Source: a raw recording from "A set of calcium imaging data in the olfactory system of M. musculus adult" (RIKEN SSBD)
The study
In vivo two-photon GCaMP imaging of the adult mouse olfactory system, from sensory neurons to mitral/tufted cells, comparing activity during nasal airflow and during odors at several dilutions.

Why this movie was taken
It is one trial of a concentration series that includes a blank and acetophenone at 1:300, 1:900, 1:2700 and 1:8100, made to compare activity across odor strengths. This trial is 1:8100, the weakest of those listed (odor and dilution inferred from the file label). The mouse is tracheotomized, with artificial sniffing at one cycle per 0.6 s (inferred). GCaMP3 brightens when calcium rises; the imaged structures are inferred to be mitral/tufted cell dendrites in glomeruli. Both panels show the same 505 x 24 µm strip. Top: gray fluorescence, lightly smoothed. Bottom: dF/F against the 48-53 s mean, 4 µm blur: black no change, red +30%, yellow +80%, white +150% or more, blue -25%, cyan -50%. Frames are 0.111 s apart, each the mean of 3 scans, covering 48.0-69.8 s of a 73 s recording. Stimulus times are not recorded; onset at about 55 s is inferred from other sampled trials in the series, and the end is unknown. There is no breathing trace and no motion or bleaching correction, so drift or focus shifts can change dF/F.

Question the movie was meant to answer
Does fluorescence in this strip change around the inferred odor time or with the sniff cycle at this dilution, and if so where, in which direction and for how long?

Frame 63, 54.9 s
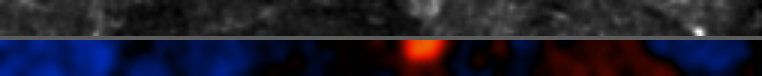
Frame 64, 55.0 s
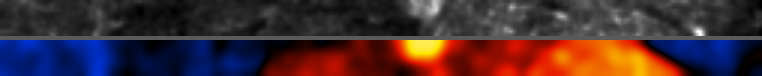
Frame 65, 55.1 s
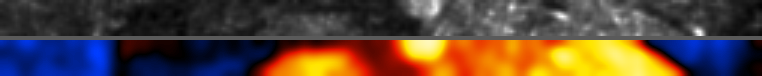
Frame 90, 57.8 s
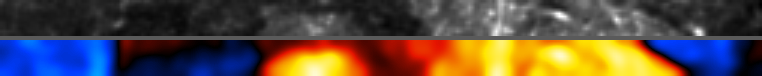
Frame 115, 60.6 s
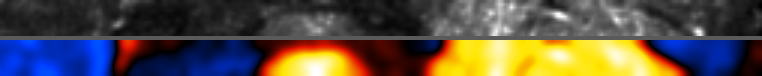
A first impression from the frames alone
The first and strongest responder shuts off during the odor response, then stays below baseline. In the frames, the focal tufts rise one frame before any other region, reach about 150% and fall through baseline by about 60.2 s. They are clearly low by 60.4 s, while the adjoining neuropil is still near 100% across a sharp border. They then stay about 15-20% low to 69.8 s. Because the undershoot starts while neighbours remain driven, it cannot be simply an odor-off rebound. Established: presynaptic GABA-B/D2 control, receptor adaptation and periglomerular inhibition can all cut strong early drive. Inference: a sensitive glomerulus may terminate its own response and keep itself suppressed for many sniffs. The earlier summary says the time course recurs at every dilution, which makes a chance focus drift less likely.

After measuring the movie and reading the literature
Fastest odor patch fades while its neighbors persist
In four odor trials on one mouse, a small patch of the brain's smell center that responded slightly before its surroundings faded to about its resting brightness within four to five seconds while nearby tissue stayed bright, but a real self-imposed dip below rest while the neighbors were still active could not be shown, because the no-odor trial dimmed about as much.

What could not be shown comes first. The claim that this unit drops below rest while its neighbors are still driven fails against the blank: displayed dF/F in the tuft is deeper than the blank in 0 of 4 odor trials. A scattered-light correction leaves only a small excess, and blank windows change by -0.34 to +0.54 at that time. Axial drift, sensory input and inhibition could not be tested.

What is seen is a clear difference in time course. Of 33-34 odor-responding windows in each trial, the same three, forming one cluster at the tufts, have fallen below 15% of peak by 60-61.2 s in 4 of 4 odor trials. All others keep at least 36%. The tuft loses half its signal by about 57.0-57.2 s and reaches baseline at 58.7-60.1 s, whereas neuropil reaches half-off only at 61.2-61.5 s. It has the earliest half-rise in 4 of 4 trials, but once each region is scaled to its own response it leads sustained R2 by only 0.04-0.05 s and neuropil by 0.08-0.09 s. It has the largest raw rise in 3 of 4.

After the response the tuft is dimmer than the blank in 4 of 4 trials, narrowly so late in two of them. The dip is not private to it: 22-27 of 33-34 responding windows are more than 0.1 below the blank early and 16-25 late. Against my reading, the tuft is the deepest window early in 3 of 4, so a local component may exist; late, it is not among the three deepest in any trial.

Movement is unlikely to produce the shut-off: shifts after the response are at most 0.3 px, although one block reads 2.1 px during it, where the response reshapes the image. Averaging three scans limits the timing, and blur and the black level affect dip sizes, but none of these would produce the same fading cluster in four trials.

The best account is fast adaptation in one unit followed by a shared after-suppression (inference, about 75%). Reduced sensory drive, presynaptic or periglomerular inhibition and lateral inhibition all remain. Imaging sensory terminals and dendrites together, with several blanks, would separate them.

The record has no paper text and the source paper was not found. The nearest opened paper, PMC8059884, already reports adapting, sustained and suppressive mitral/tufted glomeruli mirrored in glutamate input. What is left is one further example, in one mouse and one strip, with a similar half-decay at four dilutions.

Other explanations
Percentages for 1-3 are inference about the main cause of the shut-off; the remainder is mixed or other.
1. Self-termination by presynaptic GABA-B/D2 or periglomerular inhibition in this unit. For: neighbors stay driven; the early dip is deepest here in 3 of 4 trials. Against: the dip is shared with regions that did not shut off. Untested. About 25%.
2. Less sensory drive (receptor or sensory neuron adaptation). For: PMC8059884 found dendritic calcium mirrors glutamate input. Against: half-decay hardly changes with dilution, though responses look near saturation throughout. Untested. About 40%.
3. Lateral inhibition from sustained neighbors. For: they persist, and the left glomerulus is suppressed throughout. Against: the lead over R2 is only 0.04-0.05 s when scaled. Untested. About 20%.
4. Slow change not due to odor. For: the blank tuft dims as much at 60-61 s and blank windows vary widely. About 60% as the main cause of the undershoot during the response; below 5% for the shut-off.
5. Movement or focus. Against: same three windows in 4 of 4, small post-response shifts. Axial drift untested. Below 10% for the shut-off; a contribution to the late dip is possible.
6. Indicator or bleaching after-effect. Against as sole cause: mid, similarly bright in dF/F, ends near baseline.

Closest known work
Nearest: PMC8059884 (opened at passages). Glutamate input and calcium in mouse mitral/tufted dendrites show facilitating, adapting and suppressive responses over successive inhalations; the two are highly correlated, and suppression usually comes with less glutamate. Same: adapting and sustained glomeruli for one odor. Differs: adaptation there often grew with concentration; here half-decay is similar across 27-fold. Left as new: only this specific pairing, a slightly earlier unit fading to baseline beside sustained tissue at four dilutions.
PMC8474650 (opened at passages): mitral/tufted output declines across repeated pulses with relatively stable input; differs because this is within one odor period.
PMC11908152 (opened at passages): smaller responses at high concentration, stated not to be rapid adaptation; a different effect.
PMC3610170 (opened at passages): habituating mitral/tufted responses across sniffs.
PMC4585128 (not opened; abstract opening): habituation after a 30 s odor, reduced peripheral input per its title.

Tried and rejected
Movement as cause of the shut-off: rejected. Scattered light hiding a deeper dip: correction leaves 0.6-5.0 units over one blank, not decisive. Fixed-threshold latency: overstated the lead, replaced by scaled latency. Dose-dependent decay: half-decay unchanged; the late part is fastest at 1:300 but zero crossing is not monotonic. Tuft sniff modulation as proof of silencing: falls in 3 of 4, not clearly in 1:2700, and partly recovers. The 'pre' maxima in a check include odor onset and were ignored. My first draft's 0.15-0.19 s lead, 5-7% saturation and '75-85 elsewhere' were corrected.
Processing: each frame averages 3 scans, so leads under 0.11 s are interpolated. The 4 µm dF/F blur mixes neighbors near the border, but the less-smoothed gray panel shows the same border. The strip clips the unit's top, so its extent is unknown. The excerpt ends at 69.8 s, so recovery was not seen. Contrast black level changes gray percentages, so displayed values are given too. None of these could create the shut-off; they could change the size of the dips and leads.

